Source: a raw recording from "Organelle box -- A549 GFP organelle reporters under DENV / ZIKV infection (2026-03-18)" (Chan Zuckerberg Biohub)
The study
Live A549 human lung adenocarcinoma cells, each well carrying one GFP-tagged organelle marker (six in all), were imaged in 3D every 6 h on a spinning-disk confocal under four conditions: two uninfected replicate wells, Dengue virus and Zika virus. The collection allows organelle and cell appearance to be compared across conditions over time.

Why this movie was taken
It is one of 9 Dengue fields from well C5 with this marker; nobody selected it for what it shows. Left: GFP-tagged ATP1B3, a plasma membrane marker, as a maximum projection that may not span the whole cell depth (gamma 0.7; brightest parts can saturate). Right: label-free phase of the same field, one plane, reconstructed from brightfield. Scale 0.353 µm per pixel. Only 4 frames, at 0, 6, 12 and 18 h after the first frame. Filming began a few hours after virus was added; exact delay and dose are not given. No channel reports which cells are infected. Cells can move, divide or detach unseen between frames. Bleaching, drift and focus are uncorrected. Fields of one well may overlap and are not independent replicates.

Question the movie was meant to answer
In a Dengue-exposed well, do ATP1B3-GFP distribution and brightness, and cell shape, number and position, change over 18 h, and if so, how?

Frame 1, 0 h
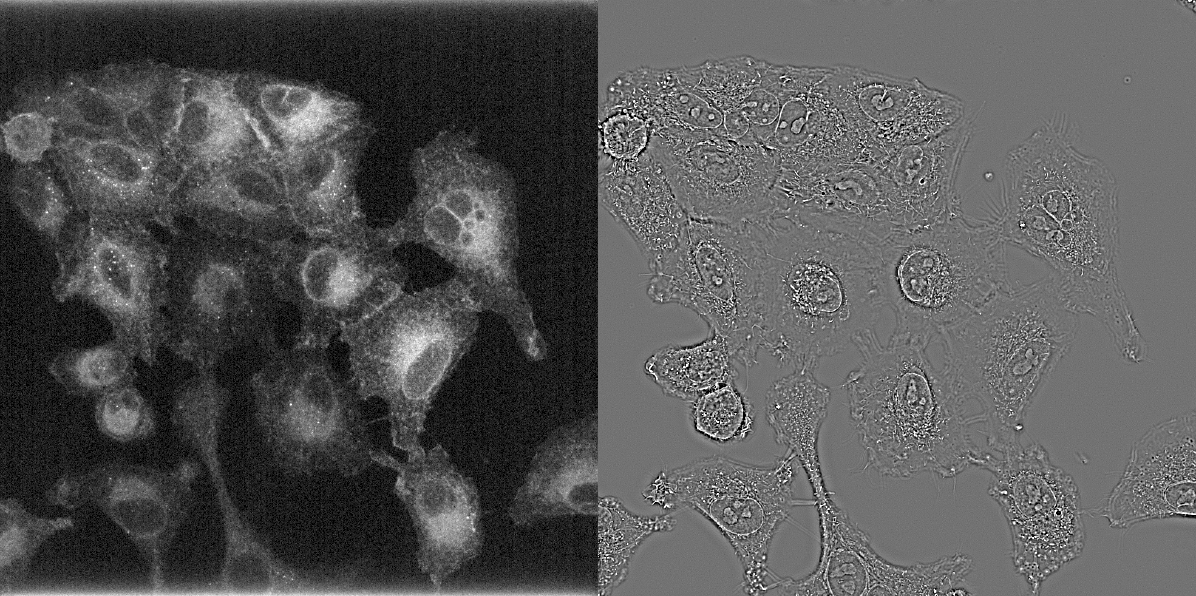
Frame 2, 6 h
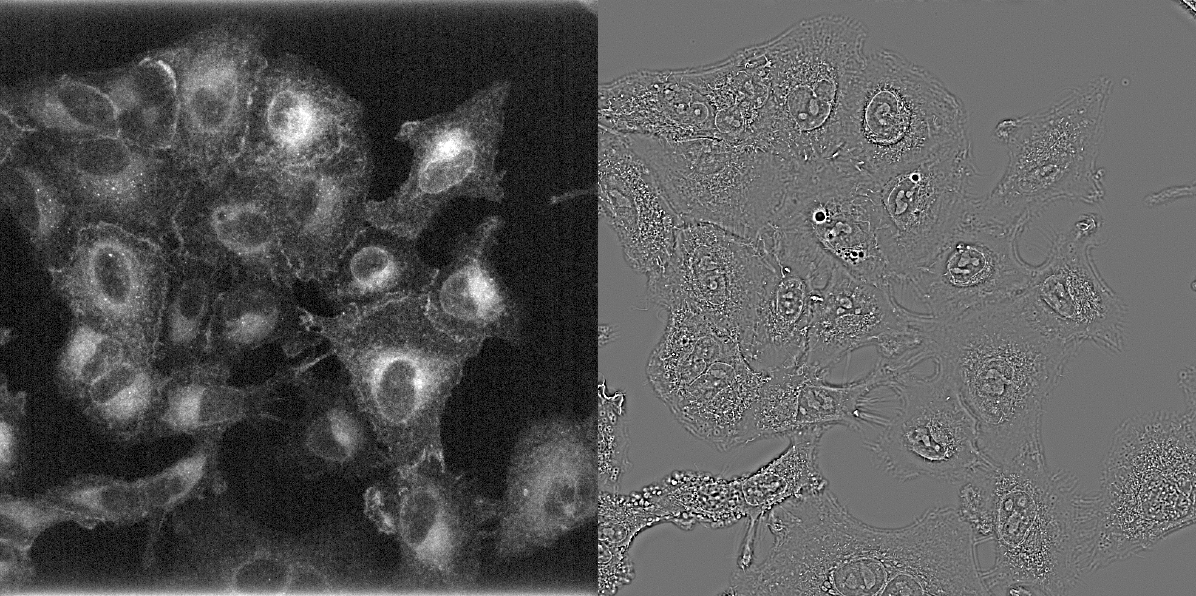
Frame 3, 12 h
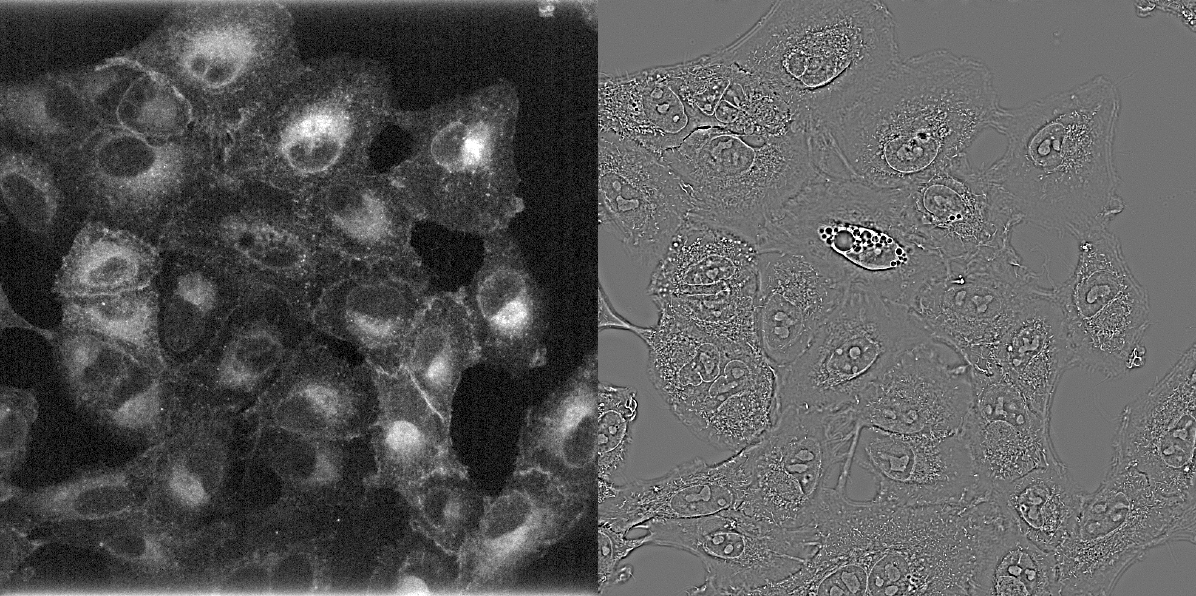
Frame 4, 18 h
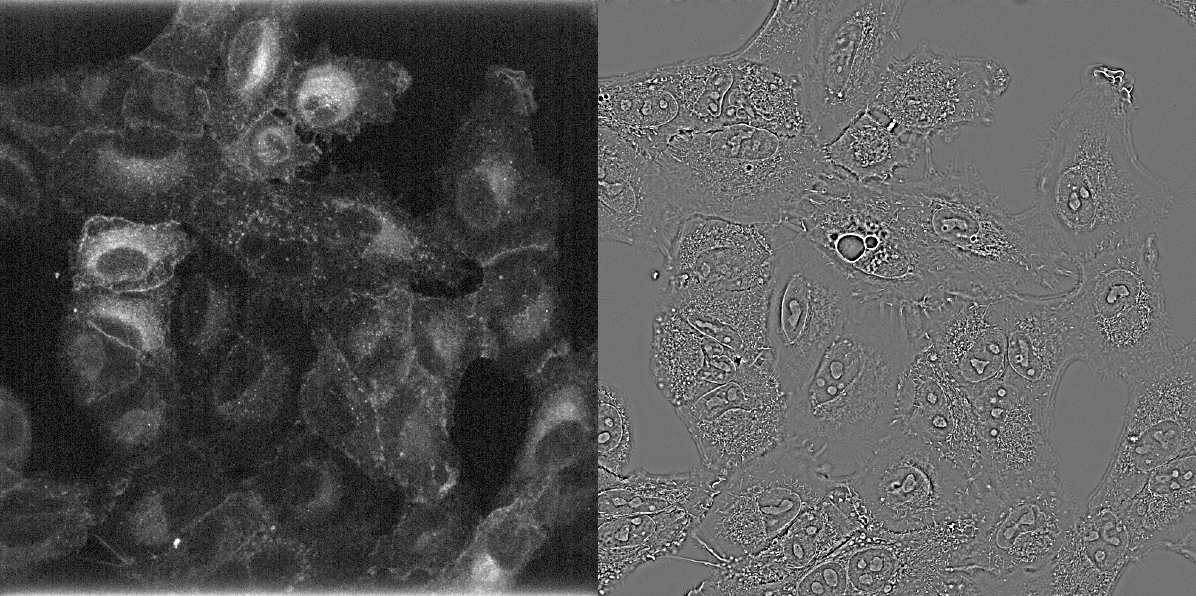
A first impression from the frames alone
Progressive vacuolation in one cell that stays spread, ending with one dominant vacuole. Seen: a few round vacuoles at 6 h, many crowded around the nucleus at 12 h, then one of about 9.5 µm with fewer small ones at 18 h. Their interiors are optically thinner than cytoplasm and exclude ATP1B3. Inference: treated as spheres, the largest goes from about 7 to 9.5 µm, roughly a 2.5-fold volume rise in 6 h. Fusion with small vacuoles may supply part of this and net fluid uptake the rest. Fusion alone should conserve total vacuole volume, so the two can be separated. Known: swollen endosomes, macropinosomes and dilated ER can all look like this, and flaviviruses remodel ER and enter through endosomes. The cell does not round up, so this is not visibly terminal. Infection status is unknown, and the cell's identity across 6 h gaps is probable rather than certain.

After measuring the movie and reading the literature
One cell fills with swelling, clear vacuoles
In a dengue-exposed dish, probably the same single lung cancer cell gained many clear bubbles and then kept one dominant 9-micrometre bubble without visibly dying, but lone bubbles up to about 5 micrometres also appear in uninfected cells, so the virus cannot be named as the cause.

What cannot be tested comes first: no channel reports infection, no marker identifies the vacuoles, and there is one phase plane every 6 h. Cause and mechanism are therefore inference, and the finding rests on 1 cell in 1 of 6 movies examined.

Most A549 cells in this dengue-exposed field look ordinary for 18 hours. One island cell does not. At 0 h the likely same cell has only tiny dark dots. At 6 h it has one round, clear vacuole of 3.35 µm and a small cluster beside the nucleus; at 12 h dozens crowd the nucleus around one of 7.24 µm; at 18 h one of 9.35 µm dominates, with a second of 4.41 µm and fewer small ones. The largest vacuole is also a dark hole in ATP1B3-GFP each time. A maximum projection would fill such holes rather than make them, so it is not a trick of phase focus. The observation is confirmed. Cell identity remains an inference, helped by a vacuole-bearing neighbour that stays beside it.

The volume argument is only partly supported. Between 6 and 12 h visible vacuole volume rises 5.5- to 7.5-fold, more than fusion of what was visible at 6 h could give. Between 12 and 18 h the largest rises 2.15-fold if spherical, and the visible total 1.5- to 1.9-fold. But small vacuoles are near the pixel limit, other planes are unseen, and a flattened vacuole would gain little enough for merging alone. Fluid uptake and fusion cannot be separated in that interval.

Is it viral? In a second field of the dengue well several cells carry clusters of small dark vacuoles. Against that, 2 of 3 uninfected fields, both from well B5, have isolated vacuoles of the same appearance, 3.0 to 5.5 µm across. None has dozens in one cell, but one extreme cell in one well cannot establish a difference, and my detectors were too unspecific to compare conditions.

The best reading is endolysosomal or macropinosome-type vacuoles enlarging, perhaps merging, in one cell, cause unknown. My impression that ATP1B3 puncta ring the cluster at 18 h did not hold up: 11-24% of random boxes in the field contain as many, although at 12 h only about 2% do. Dilated ER remains possible.

The record names no paper and does not mention vacuoles. The nearest work opened is drug-induced, macropinosome-derived vacuolation in A549; vacuolation by BK polyomavirus and by flaviviruses, and coalescence into one giant vacuole in detached mammary cells, are also known. What is left is one live example of unknown infection status. Counting vacuolated cells blind across all 33 fields of this marker, with the 3D phase stacks, would be the cheap next step.

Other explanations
1) Dengue-driven vacuolation (swollen ER, paraptosis-like, or overloaded endosomes), about 20%. For: clusters of small vacuoles recur in DENV_5 of the same well; flavivirus vacuolation is documented. Against: one dengue well, no infection reporter, one extreme cell only, single vacuoles in 2 of 3 uninfected fields.
2) Early death or degeneration unrelated to virus, about 12%. For: GFP in the cell falls relative to the field. Against: nucleus and granular cytoplasm are present at 18 h, no rounding.
3) Lipid droplets, about 6%. For: round and GFP-free. Against: contrast opposite to dense structures in the same plane, and a 9 µm size. No lipid dye.
4) Engulfed or overlying cell, or different cells in each frame, about 7%. For: sharp lens-shaped rim at 12 h, 6 h gaps. Against: the nucleus lies within the vacuolated body and a consistent neighbour persists.
Artefact: the one-plane phase reconstruction adds halos and can invert contrast with focus, so small dark dots may partly be this, and vacuoles in other planes are missed. The maximum projection would tend to fill holes in GFP, not create them, so the largest vacuole, seen in both channels at three times, is real.

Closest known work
Nearest opened: PMC9267113 (passages): jaspine B causes macropinosome-derived vacuoles in A549, and the text describes methuosis vacuoles fusing into larger ones. Same cell line and kind of event; differs in being drug-induced and toxic. What is left as new is only one live example in a dengue-exposed well.
PMC11581322 (opened, passages): BK polyomavirus causes transient endolysosomal vacuoles, imaged live. Adherent epithelial cells; different virus and cell, with markers.
PMC4018392 (opened, passages): tick-borne encephalitis virus vacuolates Caco-2 without detachment at 48 h, with dilated rough ER. Related flavivirus; fixed samples.
PMC6971992 (opened, passages): review citing Monel 2017, Zika ER-derived vacuoles by time-lapse, leading to paraptosis-like death. Monel itself was not opened.
PMC11542918 (opened, passages): small vacuoles enlarge and merge into one giant vacuole; same sequence, but in suspended, actin-disrupted mammary cells and suppressed by attachment.
PMC1082913 (not opened, abstract opening only): dengue-exposed monocytes form huge vacuoles by phagocytosis and macropinocytosis.

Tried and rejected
A strict dark-disc detector missed the grey-centred large vacuoles, and a shell detector flagged 16-140 spots per frame everywhere and missed the 7.2, 9.4 and 5.5 µm vacuoles; neither is used as evidence of absence or to compare conditions. Large vacuoles in other movies were found by eye and measured by radial edge fit. One fit, of a neighbour's vacuole at 12 h, failed (0.18 µm) and is ignored. The impression that ATP1B3 puncta specially surround the vacuoles at 18 h was tested against random boxes and dropped. No blind comparison of conditions was possible. A file listing showed other movie folders, which were not used; only the five opened movies were examined.

